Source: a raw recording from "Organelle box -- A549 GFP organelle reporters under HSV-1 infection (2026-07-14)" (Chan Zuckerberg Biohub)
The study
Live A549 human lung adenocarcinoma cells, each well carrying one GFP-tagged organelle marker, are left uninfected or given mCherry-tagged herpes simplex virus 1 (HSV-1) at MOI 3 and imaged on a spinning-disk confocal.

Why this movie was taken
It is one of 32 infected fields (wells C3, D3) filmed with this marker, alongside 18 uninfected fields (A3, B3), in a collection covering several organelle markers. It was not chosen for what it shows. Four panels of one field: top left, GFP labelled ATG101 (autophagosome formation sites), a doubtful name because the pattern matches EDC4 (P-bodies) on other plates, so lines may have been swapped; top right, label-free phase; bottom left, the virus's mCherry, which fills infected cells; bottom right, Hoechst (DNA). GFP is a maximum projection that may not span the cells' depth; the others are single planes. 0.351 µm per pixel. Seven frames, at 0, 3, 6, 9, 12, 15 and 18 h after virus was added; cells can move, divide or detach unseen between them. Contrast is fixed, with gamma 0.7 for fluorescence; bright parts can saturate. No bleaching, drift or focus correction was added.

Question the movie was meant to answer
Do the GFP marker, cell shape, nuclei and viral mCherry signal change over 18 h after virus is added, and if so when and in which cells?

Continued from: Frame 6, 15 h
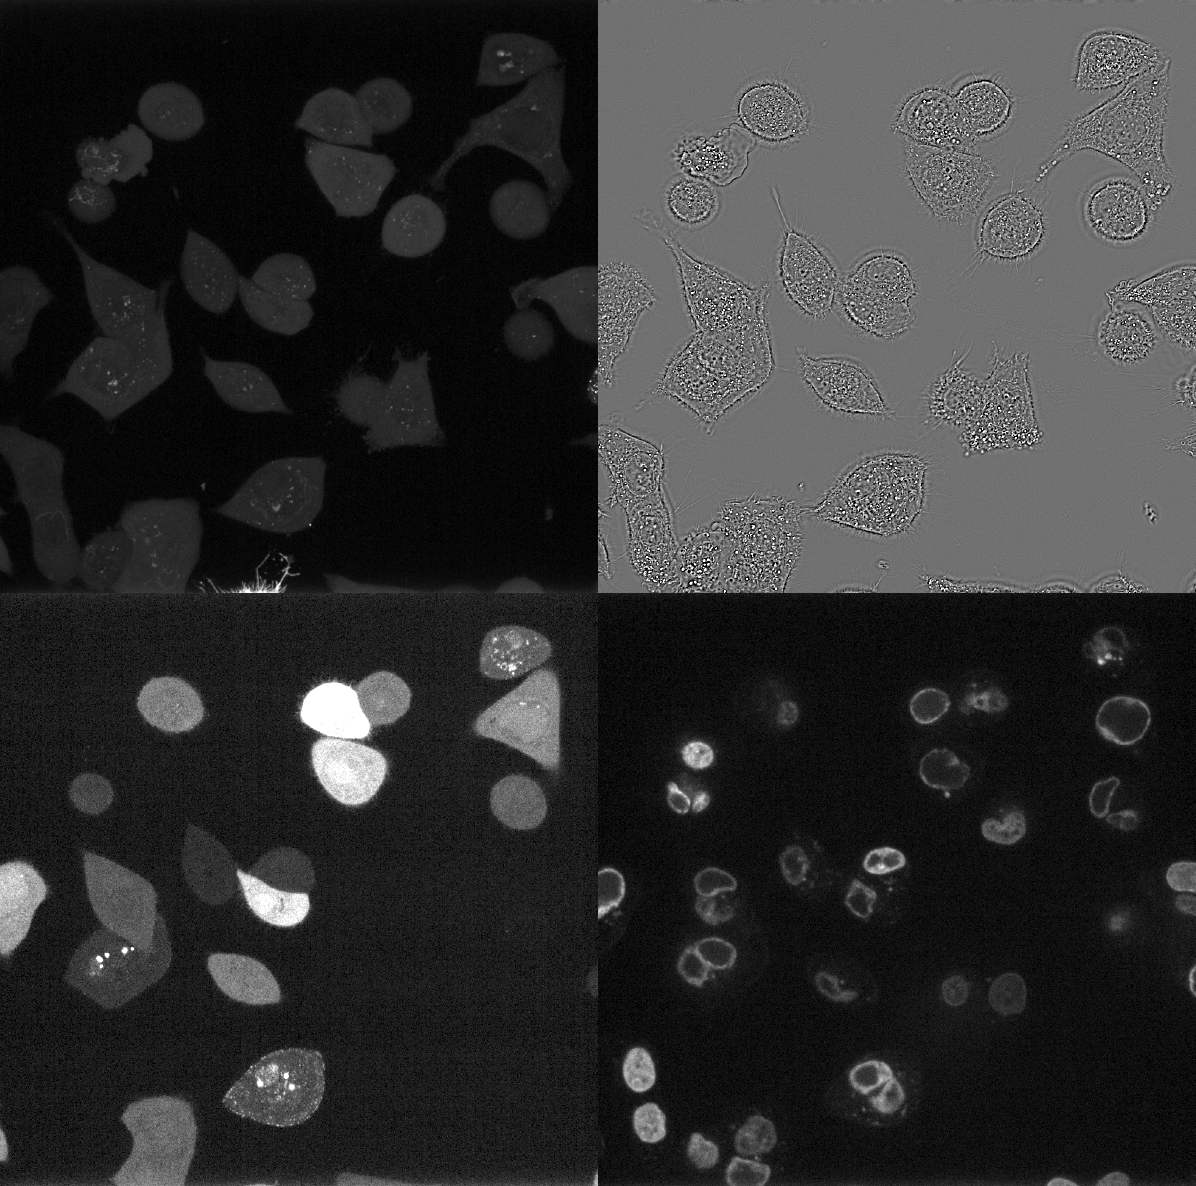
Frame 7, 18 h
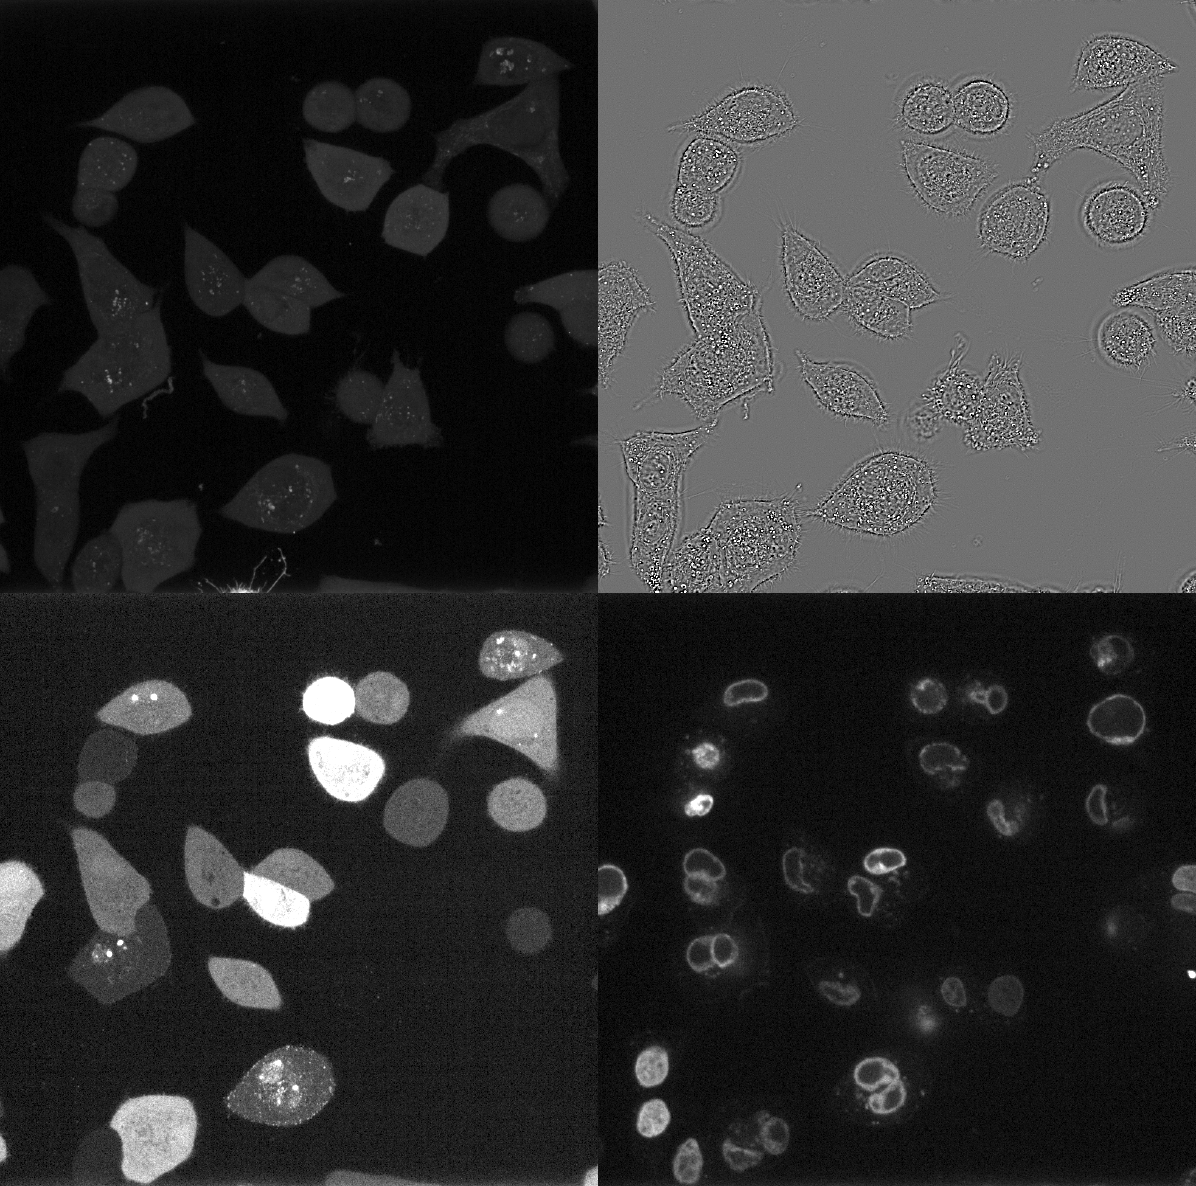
HSV-1 expression is still spreading at 18 h. At least four more cells switch on mCherry, including the spread central cell that rounded while dark at 15 h. Its nucleus is now a lobed rim, repeating the rounding, hollowing and reporter sequence.

The irregular upper-left cell has become smooth and rounded with faint mCherry, and its GFP threads have given way to discrete puncta. Its irregularity therefore looks like a passing phase of infection rather than death. Its larger neighbour re-spreads again and acquires two bright intranuclear mCherry foci, so shape cycles while viral products build up.

The broad lower-left cell is now among the brightest, and its small neighbour has become faintly positive with its nucleus still filled. The tapered cell and the bright central cell's partner also brighten, and the partner's border stays sharp, still arguing against fusion. The ruffled pair and the elongated cell at the lower left remain negative with filled nuclei.

Across the movie, chromatin displacement tracks strong infection most consistently, although two newly positive cells lack it. GFP puncta persist in many strongly infected cells. Diffuse GFP has fallen to about half its starting level, even in the negative ruffled pair, whereas three uninfected fields end near or above theirs, so bleaching alone is unlikely to explain it.

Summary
HSV-1 takes over the host nucleus, replicating and transcribing its DNA there while viral proteins reshape the cell. These A549 cells underwent that takeover asynchronously. No cell showed mCherry at 0 or 3 h, although rounding had begun by 3 h. Two cells expressed it clearly at 6 h, about ten at 9 h and at least fifteen at 12 h, and recruitment continued through 18 h. Many cells rounded before detectable reporter, and several later re-spread while mCherry rose, so rounding was often neither terminal nor permanent. The cells' covered area fell from about 59% of the field to 32% with no mitosis seen, while uninfected cells kept dividing and spread to cover about 90% or more.

From 6 h, and clearly from 9 h, infected nuclei changed from filled, textured chromatin to rims or crescents. Replication compartments pushing host DNA outward are the likeliest cause (as in PMC5378911), though no viral marker identifies them. Late starters repeated the sequence, as in the spread central cell: rounded but dark at 15 h, then mCherry-positive with a lobed rim at 18 h. The ruffled pair and an elongated lower-left cell kept filled nuclei and stayed mCherry-negative.

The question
Shape, nuclei and mCherry change clearly. Cell shape changes from 3 h, in many cells that later express mCherry; uninfected cells round mainly to divide. mCherry appears in two cells at 6 h and in most by 18 h. Hollow nuclei emerge at 6–9 h, are absent from three uninfected fields, and track strong infection best. They can precede detectable reporter, but a broad lower-left cell showed faint mCherry at 12 h while its nucleus was still filled.

The GFP marker changes in part. Bright puncta about halve by 3 h, but uninfected fields lose at least as many, so that early loss is not viral. Puncta then persist in many strongly infected cells. Diffuse GFP falls to about half by 18 h here, and declines in two other infected fields, but ends near or above its starting level in three uninfected ones. It also falls in mCherry-negative cells, so it does not follow the reporter cell by cell. Some cells gather GFP into perinuclear rings or threads at 9–15 h. Marker identity remains doubtful.

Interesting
First, infected cells show two mCherry patterns. Most fill diffusely, but the lower cell, left binucleate cell and upper-right corner cell form grains and foci from 9 h, initially intranuclear in the first two. The long-process and upper-left cells filled diffusely first and gained foci later, so the patterns may be stages rather than two viruses. Viral assembly sites or aggregates are possible causes. Capsid staining would test it.

Second, GFP rings and threads appear around the nuclei of a few cells, some still dark, and can vanish by the next frame. They also occur in another infected well but not in the uninfected fields examined. Rearranged membranes carrying an autophagy protein, or merged RNA bodies, could produce them. I am confident of the pattern, not its nature. Antibody staining for ATG101 and EDC4 would test it.

Third, the left cell probably fused with a neighbour between 6 and 9 h: their diffuse GFP differed by about a third before and was even afterwards, and its two nuclei then held different mCherry patterns, perhaps reflecting different infection stages. Confidence is fairly high. Membrane labelling and mixing of differently coloured cytoplasms would test fusion.

